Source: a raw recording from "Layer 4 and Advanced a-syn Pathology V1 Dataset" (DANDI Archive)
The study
Alpha-synuclein preformed fibrils, which seed Lewy-like aggregates, were injected into mouse primary visual cortex (V1), and neuronal calcium was imaged there in living mice: layer 4 at 3-6 months after injection, and another mouse line at a more advanced stage.

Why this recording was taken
It is one of many runs collected to follow V1 activity. It shows live Scnn1a-Cre:GCaMP8s mouse 1998 at 6 months; the file does not say whether it received fibrils or was a control. The run is labelled DG, read as drifting gratings; stimulus times are not stored. Two-photon imaging of GCaMP8s, targeted mainly to layer 4 excitatory neurons, which brightens when they fire and does not label aggregates. Left: fluorescence, fixed contrast. Right: dF/F of the same field against each pixel's 30th percentile in this clip, 0% (black) to +98% (white); fine speckle is noise and embossed edges are tissue motion. Excerpt of 150 frames, 0 to 59.6 s, each averaging 4 raw frames taken at 10 Hz, so fast events are blurred. Frames were rigidly aligned and smoothed; bleaching is uncorrected. Scale not recorded; orientation may be rotated or mirrored.

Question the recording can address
Which neurons change in calcium signal during the run, when, and how are they distributed?

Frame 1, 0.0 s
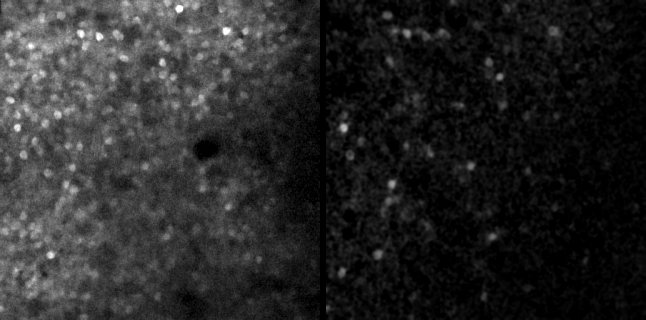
Layer 4 excitatory neurons of mouse V1 are already active as the clip opens, but only as a sparse, scattered subset. These cells are known to receive visual input from the thalamus, combine it with input from their neighbours, and pass it mainly to layer 2/3. Spikes open voltage-gated calcium channels; the calcium binds GCaMP8s and brightens the soma, then pumps and exchangers clear it. Drifting gratings should drive different cells as orientation and direction change, and in mice such preferences are typically intermixed rather than grouped in columns.

Dozens of somata are packed in a glowing background, probably neuropil plus out-of-focus cells, around a dark, cell-free gap that is likely a blood vessel. Roughly twenty somata stand above their own baseline in dF/F, most of them in the more brightly labelled tissue, while their neighbours stay quiet. One active cell forms a ring, as expected when the indicator fills cytoplasm but not the nucleus. The dim tissue beyond the vessel shows little activity, though weaker signal there could hide it.

Bright resting fluorescence alone need not mean firing, since expression also varies. Without stimulus times, evoked and spontaneous activity cannot be separated, and this mouse's fibril status is unknown.

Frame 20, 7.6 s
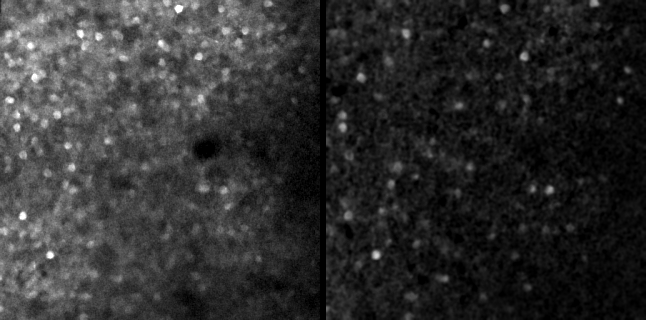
The active subset of layer 4 neurons has largely turned over, with some cells falling quiet as others start firing. Most of the opening row near one edge of the field has faded, apart from one soma that is active again. After an early lull, shared activity surges: at 2.4 s the diffuse signal jumps across the field within 0.4 s, and a tight cluster next to the vessel flares with a halo, probably neuropil or out-of-focus neighbours. That suggests a burst of shared input. The halo has faded by 4.0 s, but the two strongest cluster cells still hold about half their peak. A soma that lit up at the same time elsewhere fades over several seconds. GCaMP8s normally decays faster than that, so this cell probably kept firing.

Of two neighbours at the far side from the vessel, one stays active throughout and the other joins it clearly by 6.4 s. Now two somata just across the vessel and a few in the dim tissue are active, so that region is not silent. Changing gratings could produce this turnover, but so could spontaneous activity. The field-wide background is lowest near 1.6 and 5.2 s, which may reflect quieter neuropil or slight focal shifts.

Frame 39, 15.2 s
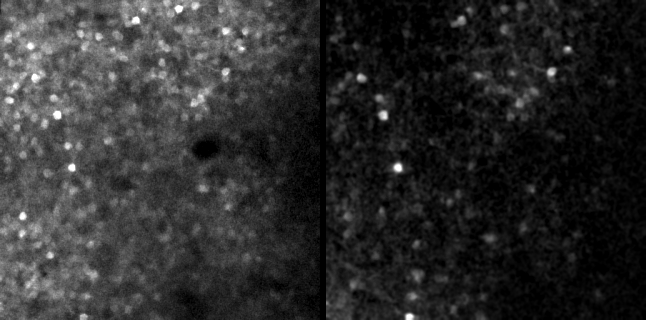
Layer 4 keeps handing activity from one small group of neurons to another, but the groups differ in how long they stay active. By 10.0 s a wave of scattered somata in the brightly labelled tissue has risen together, suggesting shared drive. The two cells across the vessel had faded by 8.8 s, though one of them rebrightens with this wave before fading again. One soma from the wave stays bright through 15.2 s. GCaMP8s should clear much sooner, so it probably keeps firing; its close neighbour rises with it but weakens by 14.0 s. The long-active pair finally drops to near baseline by 15.2 s.

At 13.2 s the diffuse signal reaches its highest level so far, and a tight patch of lower-left cells farther from the vessel flares with a halo. The patch peaks by 13.6 s and then declines as another soma brightens sharply by 14.8 s and somata beside the vessel rise with a diffuse halo again. The field-wide background dips at 14.0 s while active somata stay bright and sharp, which fits quieter neuropil better than lost focus. Grating changes could drive this sequence, but it cannot be tested here.

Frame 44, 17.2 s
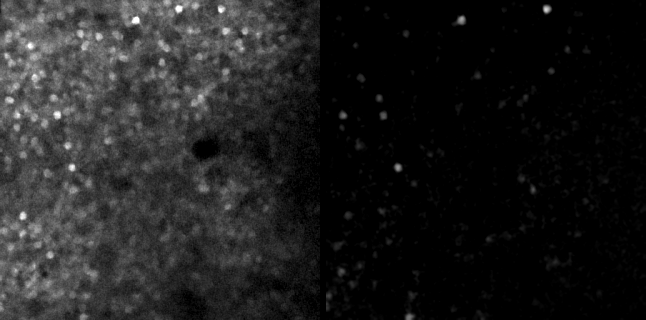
Layer 4 is moving into a quieter phase, with most of the population falling silent while a few neurons still fire or start to. The diffuse signal is still raised at 16.0 s but drops from 16.4 s, and the group beside the vessel sinks with its halo. Somata stay sharp, so a fall in shared neuropil activity is more likely than lost focus, though a slight depth shift could contribute.

The soma that had brightened sharply by 15.2 s fades steadily over the next 2 s, probably as its firing tapers and calcium is cleared. Near it, one soma rises by 16.0 s and is nearly gone by 17.2 s, while another, farther from the vessel, peaks at 16.4 s and fades too, which fits brief bursts. Against this decline, one soma at the field edge in bright tissue switches on at 16.8 s and is among the strongest by 17.2 s. A stimulus ending or changing could explain this, as could a spontaneous lull.

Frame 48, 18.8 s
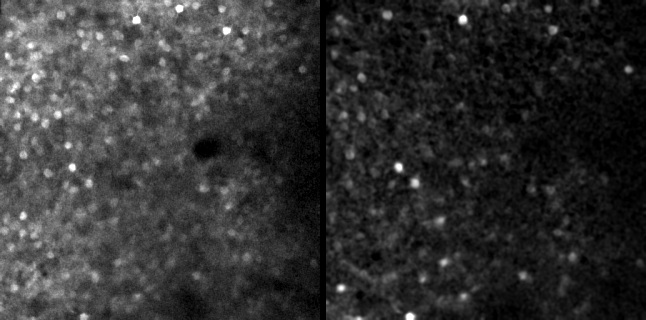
The lull is brief: layer 4 becomes active again within about 0.4 s, recruiting a partly new set of neurons. The diffuse signal starts rising at 17.6 s and keeps climbing, probably as shared neuropil input returns. Somata join at different times. The neighbour of an already active cell in the left-hand tissue rises from 17.6 s and is bright by 18.0 s, while the first cell strengthens too. Others farther from the vessel follow at 18.0 to 18.4 s, and one in the dim tissue at the far edge becomes clear only by 18.8 s. These staggered onsets fit firing better than a pure depth shift, though faint elongated processes appearing at 18.8 s could be either active neurites or tissue moving into focus.

The edge soma that switched on at 16.8 s fades against this rise, so its drive was probably different. The adjacent pair may share input or tuning, but this short coincidence cannot show that, and a new grating or a spontaneous upswing could explain the recovery.

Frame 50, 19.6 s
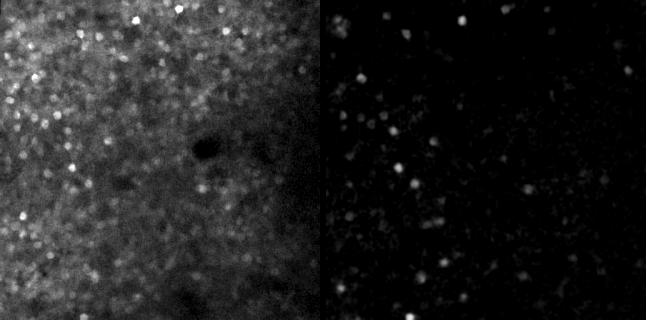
The shared upswing in layer 4 collapses, yet a partly renewed set of neurons keeps firing. The diffuse signal falls somewhat by 19.2 s, then abruptly across the whole field by 19.6 s while somata stay sharp. Neuropil quieting is possible, but so uniform a drop could also include a slight depth or brightness change.

Against this drop, several neurons have newly joined. A soma close to the adjacent pair brightens by 19.2 s and holds; another nearby joins more weakly at 19.2 s and also holds, standing out more as the background falls. Near the bright-tissue edge, a soma and a small cluster of cells also emerge, so local drive probably persists. The adjacent pair stays active but dims by 19.6 s, partly with the background. A soma beside the vessel strengthens by 19.2 s, then weakens.

The elongated processes have gone by 19.2 s, so they were either briefly active neurites or tissue passing through focus. Dark round spots near them are a different matter: two mark somata lying below their own baseline, one of which was strongly active until about 13 s, and they show only while surrounding neuropil is raised. Grating-driven and spontaneous turnover still cannot be separated.

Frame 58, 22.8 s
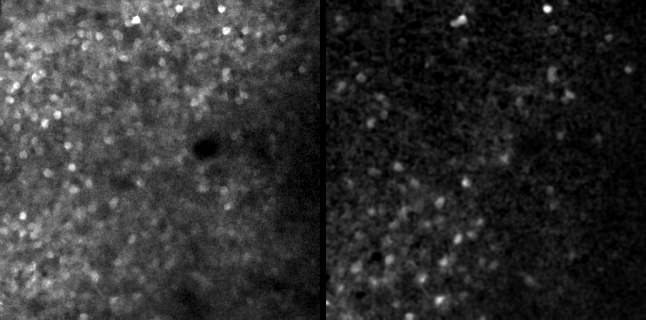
Layer 4 sinks into a near-silent lull, then recovers with a largely different active set. Most somata and the diffuse signal fade through 20.8 s, as expected when firing falls and calcium is cleared. The adjacent pair outlasts most others but then diverges: one cell rebrightens at 21.2 s and weakens by 22.4 s, while its neighbour dims earlier, so their earlier coincidence need not mean shared tuning.

Recovery is staggered. The diffuse signal returns at 21.2 s, and by 21.6 s a soma at the edge of the bright tissue is firing strongly and stays bright. By 22.4 s a neighbour of a long-active soma has joined, with a loose group beyond the vessel and several cells in the lower-left tissue.

At 22.8 s that lower-left recruitment broadens sharply along with its diffuse signal, suggesting shared local input. Several somata were already rising at 22.4 s, and the tissue shifts sideways by less than a tenth of a cell's width, too little to create the jump, though a depth change cannot be excluded. The two dark spots seen at 18.8 s are back in the same places, as quiet somata outlined by active surroundings rather than signs of displacement. A thin process there may be an active neurite.

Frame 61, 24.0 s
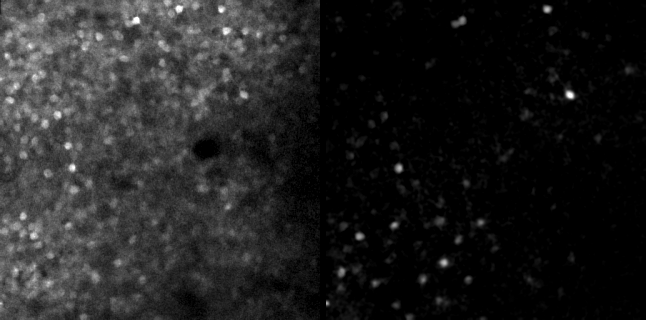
Layer 4's broad lower-left recruitment narrows to a smaller set of strongly active neurons, and membership keeps changing. One soma there strengthens by 23.2 s and holds, and another peaks then and stays bright. A third is weak at 23.2 s and clear by 23.6 s. Several earlier participants, including a bright cell nearer the vessel, fade over the same second, probably as their firing ends and calcium is cleared.

Well away from this group, a soma near the border between bright and dim tissue jumps within 0.4 s and is still among the strongest at 24.0 s, probably through continued firing.

The diffuse signal stays raised at 23.2 s, then falls across the field by 24.0 s. Shared neuropil activity may be subsiding, though a small depth or brightness change could add to it. The outlines of quiet somata vanish by 23.6 s simply because the surrounding signal falls. Tissue movement is in fact greatest then, though still under a tenth of a cell's width, and it adds streaky texture without removing the active somata. A grating change or spontaneous turnover could explain the sequence.

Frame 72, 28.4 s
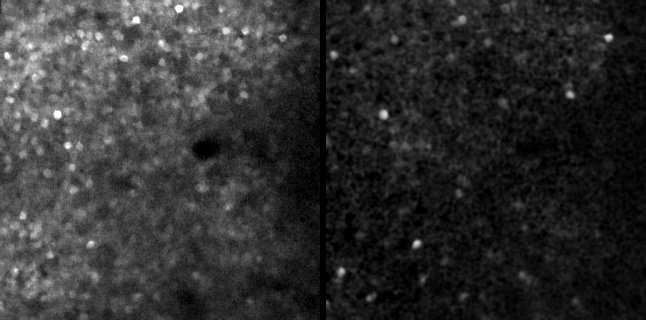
Layer 4 rebounds briefly at 24.4 s, goes through another lull and then recruits a small, widely spread set of neurons. The diffuse signal returns for a moment at 24.4 s while the lower-left cells are still active; they and the soma above them then fade through 25.6 s, as expected when firing stops and calcium is cleared. The soma near the bright-dim border also weakens but never reaches baseline, so it probably keeps firing at a lower rate.

The diffuse signal returns across the field at 26.4 s, before most somata brighten, which fits shared neuropil input arriving first, though a brightness or depth change could look similar. One soma in the left-hand tissue, faintly active then, climbs until 27.6 s and holds. An edge soma switches on by 26.8 s and is weakening by 28.4 s, while a lower-left soma peaks near 27.2 to 27.6 s. By 28.4 s a soma near the far bright-tissue border has newly lit up.

A lower-left cell is active again from 28.0 s after going quiet, and this is its eighth short burst: earlier ones peaked near 0.4, 4.4, 8.4, 12.8, 16.4, 21.6 and 24.4 s. So regular a return points to recurring drive with a period near 4 s, probably one grating recurring in a cycle, though stimulus times are missing.

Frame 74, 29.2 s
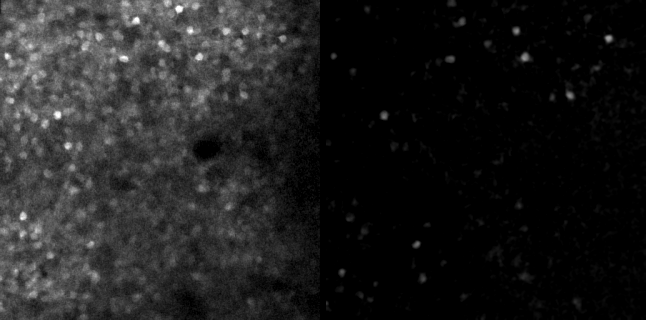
Layer 4 activity shifts toward the brightly labelled tissue, with a few neurons there starting to fire as shared background activity falls away. By 28.8 s two well-separated somata have brightened. One strengthens further by 29.2 s, when another soma near it also switches on. Their rise against a falling background points to real firing. Being close together could mean shared input, but this brief overlap cannot show common tuning.

Earlier participants weaken. The long-active soma in the left-hand tissue dims from 28.8 s, and the lower-left cell that had just returned fades too, so this bout is as short as its earlier ones. The neurons near the bright-dim border and the far bright-tissue border hold on better, probably through continued spiking.

The diffuse signal slips at 28.8 s, then drops across the whole field by 29.2 s while somata stay sharp. Quieter neuropil is possible, but so uniform a drop may include a brightness or slight depth change, which would exaggerate the dimming of fading cells.

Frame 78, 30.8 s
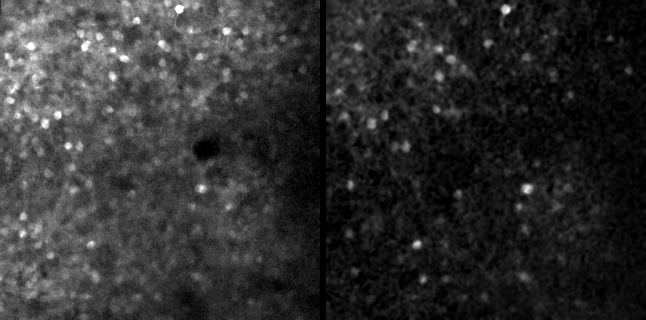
Layer 4 sinks into another lull, then is rapidly re-recruited with a largely different set of neurons. Through 30.0 s the recently active cells in the bright tissue weaken along with the diffuse signal, as expected when firing falls and calcium is cleared, though a few stay faintly above baseline.

At 30.4 s the diffuse signal returns across the field and one soma in the upper bright tissue flares first. By 30.8 s many neighbours have joined, together with a soma just below the vessel that was only weak 0.4 s earlier. Two adjacent somata in the left-hand tissue also rise together, which suggests shared drive; they are not the pair that fired around 18 to 20 s, which stays quiet. The lower-left soma rebounds.

A top-edge soma brightens strongly, and a thin curved process beneath it becomes visible. The process was also seen when this soma was bright near 3 and 9 s, so it is probably the cell's own neurite filling with calcium. Sideways tissue shift stays well below a tenth of a cell's width. The animal may have become aroused or moved; in mouse V1, locomotion increases visual responses (PMC5030095), but a grating onset is equally possible.

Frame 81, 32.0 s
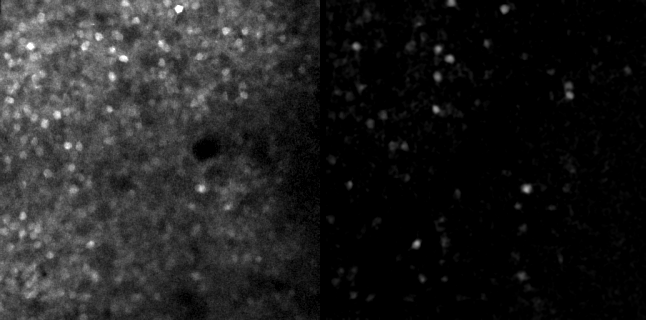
Layer 4's broad recruitment narrows to a core of neurons that outlast the shared upswing. The diffuse signal subsides from 31.2 s and drops sharply across the field by 32.0 s, as in earlier lulls. Many brief participants fade first, including the upper bright-tissue soma that had flared earliest, which is below half its peak by 31.6 s.

The core strengthens meanwhile: several bright-tissue somata, the cell below the vessel and the lower-left soma peak around 31.2 to 31.6 s, so they probably kept firing. They dim together by 32.0 s, partly with the background, but stay well above baseline.

Against that drop, the long-active soma at the bright-dim border rebounds, and a neighbour touching it switches on, faint at 31.6 s and clear at 32.0 s. That suggests fresh local or shared drive.

The top-edge soma weakens from 31.6 s and its process disappears with it. Since the two rise and fall together, falling calcium in an active neurite fits better than tissue moving out of focus, although a small depth change could contribute.

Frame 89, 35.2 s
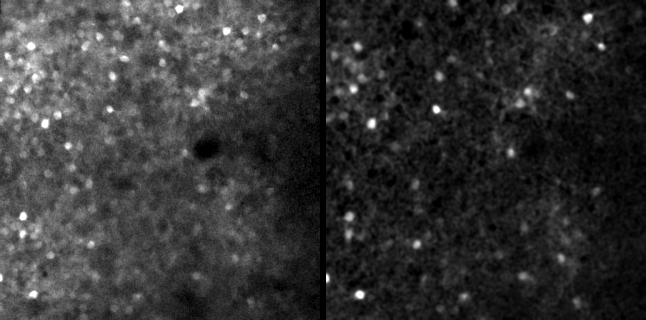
Layer 4's earlier core breaks up, while a few neurons build up activity before shared activity returns strongly. The diffuse signal rebounds briefly at 32.8 s and then sinks to a minimum at 33.6 s. The soma below the vessel is weak by 33.2 s and then lost. At the bright-dim border, the newly recruited touching cell fades by 33.6 s, so its burst was brief, while its long-active partner dips and recovers. In contrast, one core soma in the bright tissue strengthens through the lull and a left-hand soma climbs to a peak near 34.8 s, probably through sustained or increasing firing. A soma near the lower-left corner switches on at 33.6 s, when the diffuse signal is minimal, showing that local drive persists.

The diffuse signal returns from 34.4 s and peaks at 35.2 s, probably as neuropil input recovers, though slight movement may add to it. Somata beside and above the vessel, the latter with a halo, and two in the far upper tissue begin rising together at 34.4 s, so they probably share a common onset. At the left edge, one neuron weakens as its close neighbour overtakes it, so proximity does not lock their timing. Grating-driven or spontaneous recruitment could explain this.

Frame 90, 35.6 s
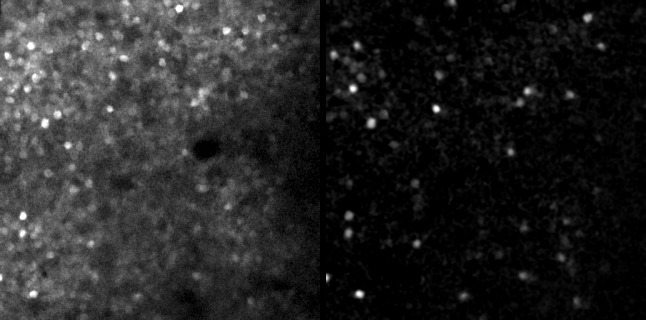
Layer 4's shared upswing ends almost as soon as it spreads, while most of the recruited neurons stay active above a quieter background. The diffuse signal falls across the whole field within 0.4 s, and the halo around the cells above the vessel largely disappears, leaving their somata distinct. Neuropil input probably subsided, but so uniform a drop may include a brightness or slight depth change, so modest dimming of somata need not mean less firing.

Differences between cells are more informative. Two somata near the left edge of the bright tissue, recruited only at 35.2 s, hold or brighten slightly against the drop, so they are probably still spiking. The left-hand core soma and the lower-left corner cell hold up well. The two recruits in the far upper tissue weaken clearly, as does the soma beside the vessel, which suggests brief bursts with calcium now clearing. In the lower-left neighbouring pair, the previously stronger cell dims more, bringing the two close to equal.

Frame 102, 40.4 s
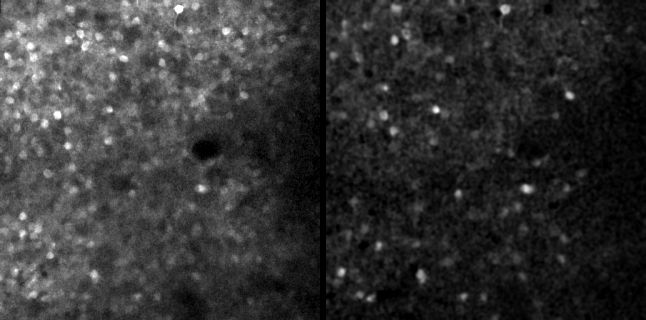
Layer 4 goes through another lull and then recruits neurons in succession. By 36.4 s the diffuse signal has fallen to near baseline, and only a few somata stay above it through 37.2 s, dimmer than before, as expected if firing tapers and calcium is cleared.

Shared activity returns from 37.6 s and is strong by 38.0 s. Several neighbouring somata in the bright tissue brighten with the long-active core cell, while a loose group across the vessel rises with a halo, suggesting shared local drive. The bright-tissue group then declines, whereas the soma below the vessel plateaus from 38.4 to 39.2 s and stays active, probably through continued firing. Lower-left cells join between 38.0 and 38.8 s, and an upper bright-tissue soma flares at 39.6 s, then weakens. In the left-hand adjacent pair, the weaker cell becomes the stronger by 40.4 s, so their activity is not locked together.

The diffuse signal climbs again at 40.0 s and peaks at 40.4 s. The top-edge soma brightens and its curved process reappears with it, as expected of an active neurite, since the tissue is almost still at this moment. The dark spots nearby are probably quiet somata against the brighter surroundings. The rise may be grating-driven or related to arousal.

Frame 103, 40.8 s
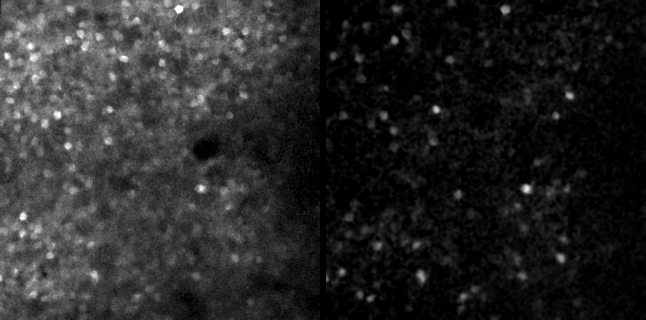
Layer 4's shared signal collapses within 0.4 s while a core of neurons stays active and a few new ones join, many of them toward the dim tissue. The diffuse signal drops across the field as the top-edge soma dims and its process fades. The tissue barely moves sideways, so quieter neuropil is the likelier cause, though a small depth or brightness change could add to it.

Against the drop, a soma in the dim tissue well below the vessel goes from faint to clearly active, and another brightens beside the already active cell near the bright-dim border. A lower-left soma also strengthens. These rises suggest fresh firing, though a small focal change could contribute.

The soma below the vessel and one in the bright tissue remain strong, probably through continued spiking. Several bright-tissue neighbours dim roughly with the background, but one small, bright cell nearly disappears, so its burst may have ended or it may have left focus.

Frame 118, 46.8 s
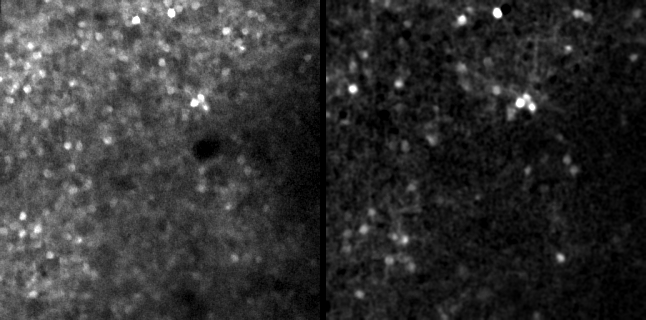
Layer 4 makes one broad recruitment, falls into one of its deepest lulls so far, then a tight local group erupts. From 41.6 to 43.2 s the diffuse signal stays high and about 40 somata are active together, including several upper bright-tissue cells and a lower-left group; one beside the vessel follows, and a soma at the far upper edge fires strongly by 43.2 s. The core soma below the vessel weakens meanwhile and is almost lost by 44.4 s. Some of the upper cells remain visible through the lull of 44.4 to 45.6 s, when nearly everything else is silent, so they probably kept firing as shared input fell.

Three touching somata above the vessel flare within 0.4 s at 46.4 s and strengthen by 46.8 s with a halo, at the site of the cluster that flared at 2.4 s. Strong shared local drive is likely, since their raw fluorescence also jumps. Lower-left cells return, as does the soma in the dim tissue well below the vessel.

The usual top-edge soma is now quiet, below its own baseline, and leaves a dark spot, while a separate neuron beside it fires strongly from 46.0 s. Other dark spots include left-hand somata that were active earlier. Thin processes may be active neurites. An arousal-related or grating-driven upswing remains possible.

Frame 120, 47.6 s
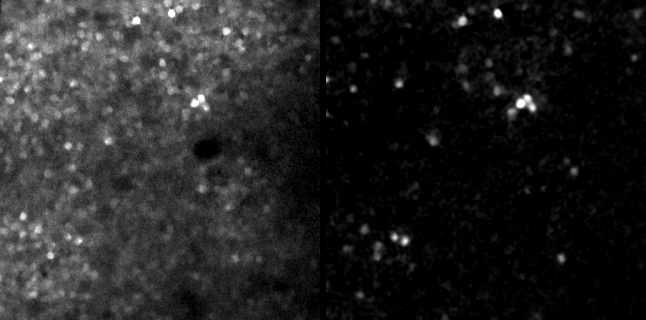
Layer 4's shared upswing drains away over 0.8 s, while the local group above the vessel keeps firing. The diffuse signal slips at 47.2 s, then falls sharply across the field by 47.6 s, as in earlier collapses; quieter neuropil is likely, and a small depth change may contribute. Against this, the three touching somata barely dim, and a weaker neighbour beside them stays active. Continued spiking under shared local drive is likely, although calcium from the first second of the burst may not yet have cleared.

In the lower-left tissue, one cell of an adjacent pair goes from weaker to bright by 47.2 s, its partner strengthens, and both hold at 47.6 s. Two fainter somata nearby emerge as several others fade. One left-hand soma falls steeply while another there holds, so its burst has probably ended.

The neuron that began firing at the top edge at 46.0 s stays at full strength. The usual top-edge cell beside it remains below baseline, but its dark outline disappears as the surrounding signal falls.

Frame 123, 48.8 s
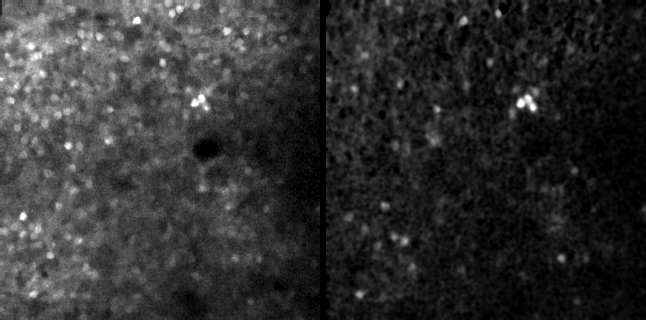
Layer 4's diffuse signal climbs again, but the rise recruits few strong neurons and the local group above the vessel dominates. The signal returns by 48.0 s, before embossed texture and a small tissue shift appear at 48.4 to 48.8 s. Neuropil input may therefore recover first, with tissue movement adding texture later.

The three touching somata stay bright throughout. They have outlasted the previous shared upswing by more than a second, so lingering calcium is now less likely than continued firing, while their weaker neighbour stays faint. The lower-left pair dims against the rising background, as expected if its burst is ending, although displacement could contribute. A small left-hand soma strengthens gradually from 48.0 s, and by 48.8 s another farther below it and one near the lower-left corner are clear, probably newly firing.

The neuron firing at the top edge since 46.0 s weakens steadily while keeping its position, so its firing is probably tapering; the usual top-edge cell beside it is still quiet. A grating-driven or arousal-related upswing remains possible.

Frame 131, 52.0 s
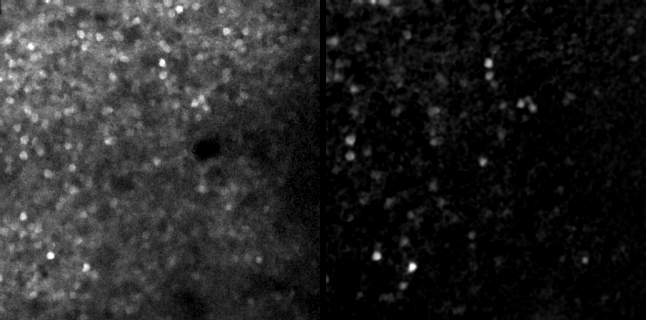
The long-lasting burst above the vessel winds down while a shared upswing recruits other layer 4 neurons. The three touching somata are still strong at 49.2 s, then weaken steadily from 50.0 s to modest signals by 52.0 s, as expected if spiking tapers and calcium is cleared.

By 50.0 s the diffuse signal peaks, and a soma on the near side of the vessel and two in the lower-left tissue have flared. The tissue shifts slightly between 49.2 and 50.4 s, but these somata stay active afterwards, so their firing is probably real. Many of the dark spots then are somata, probably quiet cells outlined by the raised background. In the dim tissue, activity passes from one soma to its neighbour, both being active at 49.2 s. In the upper bright tissue, three neighbours join in turn between 50.0 and 50.8 s; the last fades first. Staggered onsets suggest overlapping local drive without lockstep firing.

The diffuse signal drains by 51.6 s, yet two left-edge neighbours emerge more clearly by 52.0 s. Grating-driven or spontaneous turnover remains possible.

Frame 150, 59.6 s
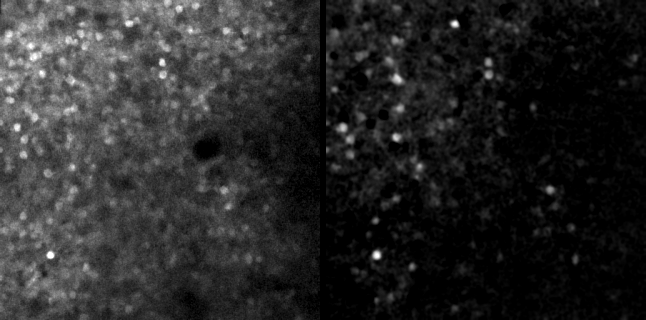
Layer 4 passes through two lulls about 4 s apart, each followed by a different active set, with no field-wide return to baseline as the clip ends. Near-silence at 53.2 s spares mainly one lower-left soma, which stays bright through 57.2 s, probably by continued firing, then weakens. By 54.4 s a tight group in the upper left-hand tissue and a separate soma nearby have flared, suggesting shared local drive. The group fades through the 57.2 s lull and is largely lost by 58.8 s, while the separate soma outlasts it, brightening again at 58.0 s and still active at the end.

The group above the vessel rebrightens unevenly at 54.4 s, one cell strongly and the others partly, so its members now differ in drive. A soma below the vessel emerges in the second lull and stays active.

The upswing from 58.0 s recruits a top soma and two lower-left neighbours; the upper leads, but the lower, active at 52.0 s, dominates by 59.6 s. The tissue is nearly still in the last second, and most dark spots are somata, several of them active earlier, that have slowly dimmed; they are probably quieter, though slow focal drift could contribute. Recurring cells could reflect repeated gratings or spontaneous activity.

